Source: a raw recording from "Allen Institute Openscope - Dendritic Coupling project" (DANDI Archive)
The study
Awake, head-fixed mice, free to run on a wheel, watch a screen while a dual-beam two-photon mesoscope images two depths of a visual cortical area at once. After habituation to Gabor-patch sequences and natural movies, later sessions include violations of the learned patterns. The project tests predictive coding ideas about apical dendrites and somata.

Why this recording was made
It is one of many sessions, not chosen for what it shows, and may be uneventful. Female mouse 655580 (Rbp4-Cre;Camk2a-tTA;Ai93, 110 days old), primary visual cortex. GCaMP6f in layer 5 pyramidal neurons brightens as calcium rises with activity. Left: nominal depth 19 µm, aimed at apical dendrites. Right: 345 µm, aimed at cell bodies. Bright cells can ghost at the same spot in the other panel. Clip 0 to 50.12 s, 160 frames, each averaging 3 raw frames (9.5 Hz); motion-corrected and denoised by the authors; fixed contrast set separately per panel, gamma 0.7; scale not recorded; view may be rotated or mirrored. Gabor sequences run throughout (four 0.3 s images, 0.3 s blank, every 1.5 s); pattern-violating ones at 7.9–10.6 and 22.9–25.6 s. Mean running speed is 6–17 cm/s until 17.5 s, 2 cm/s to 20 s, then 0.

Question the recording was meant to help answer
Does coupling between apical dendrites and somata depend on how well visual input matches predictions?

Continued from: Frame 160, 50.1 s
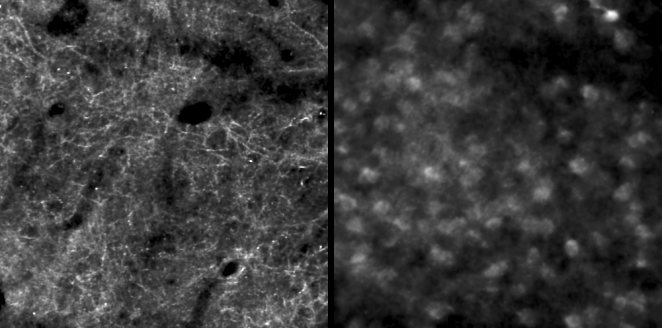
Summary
Layer 5 pyramidal neurons take input near their deep somata and on apical tufts in layer 1, and dendritic or backpropagating spikes can link the two. Here both compartments work sparsely. Somata fire brief, staggered bursts, such as the touching pair at 7.9–8.2 s, and usually clear calcium over about a second. Tuft branches fill along their length and often fall back into the mesh within a few tenths of a second, probably because thin dendrites clear calcium fast. The same tufts return: one forked group at 0.0, 17.7 and 35.6 s, another dendrite at 7.6, 19.2 and 37.2 s.

While the mouse runs, tuft events recur about every one to three seconds, the largest at 5.7–6.0, 7.6, 10.4 and 15.1 s. As it slows and stops, activity thins, and no branch-wide tuft event appears from about 20.5 to 31 s, although a few somata fire at 22.7–24.9 s. Tufts recover without running, at 31.5, 35.6, 37.2–37.8, 40.7, 42.6 and 44.8 s, then drain into a lull by 50.1 s.

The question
This movie does not answer it, but it offers candidate soma–tuft pairs. The forked tuft and one soma to its side brighten together all three times. A few short tuft segments and a soma at the field's margin do so at 12.3, 19.9 and 37.8 s. A beaded dendrite and an edge soma match at 6.0 and 15.1 s, and faintly at 10.1 s, with less certainty. No trunk is visible. The first two pairs fire together in ordinary sequences, in running or slowing and in stillness, in line with reports that coupling in mouse visual cortex is strong and unaffected by locomotion [PMC6974354]. Some weaker somatic events have no tuft signal (7.6 s), the asymmetry that study describes. Neither firm pair has a strong event in a violation block, so coupling under surprise is untested.

The first violation block includes a scattered tuft event (10.4–10.7 s), but most of it repeats at 42.6 s in an ordinary sequence. The second block has somatic flares (23.6, 24.3, 24.6 s), of which only the later ones follow the likely unexpected image, and no branch-wide tuft event. Violations are therefore neither necessary for tuft events nor reliably effective, and running differs between the two blocks.

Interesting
1. Activity is timed to the sequence. Even with violating cycles left out, new tuft and somatic calcium appears several-fold or about twofold more in the third and fourth images than in the first two. Tuning to those images, or build-up along the sequence, could explain it. I am fairly sure of the timing in this clip, though for tufts it is clear mainly during running, and unsure of the cause. Shuffled image order would test it.

2. Separated tuft segments fill together at 10.4 and again at 42.6 s, but a branching dendrite joins only the first time. So one wide tuft probably spans the repeating segments, and at 10.4 s a second neuron or branch fired with it. I am sure of the repeat, less of the identity. Volumetric tracing of each branch to its soma would settle this and the pairs.

3. One soma stays bright from 0 to 50.1 s, flaring at 1.6 and 18.0 s but otherwise steady, even in lulls (29.3 s). It could have high resting calcium, excess indicator or tonic firing. The persistence is certain, and a raised baseline seems likelier than bursting. Targeted electrical recording and a calcium-insensitive reference label would distinguish these.

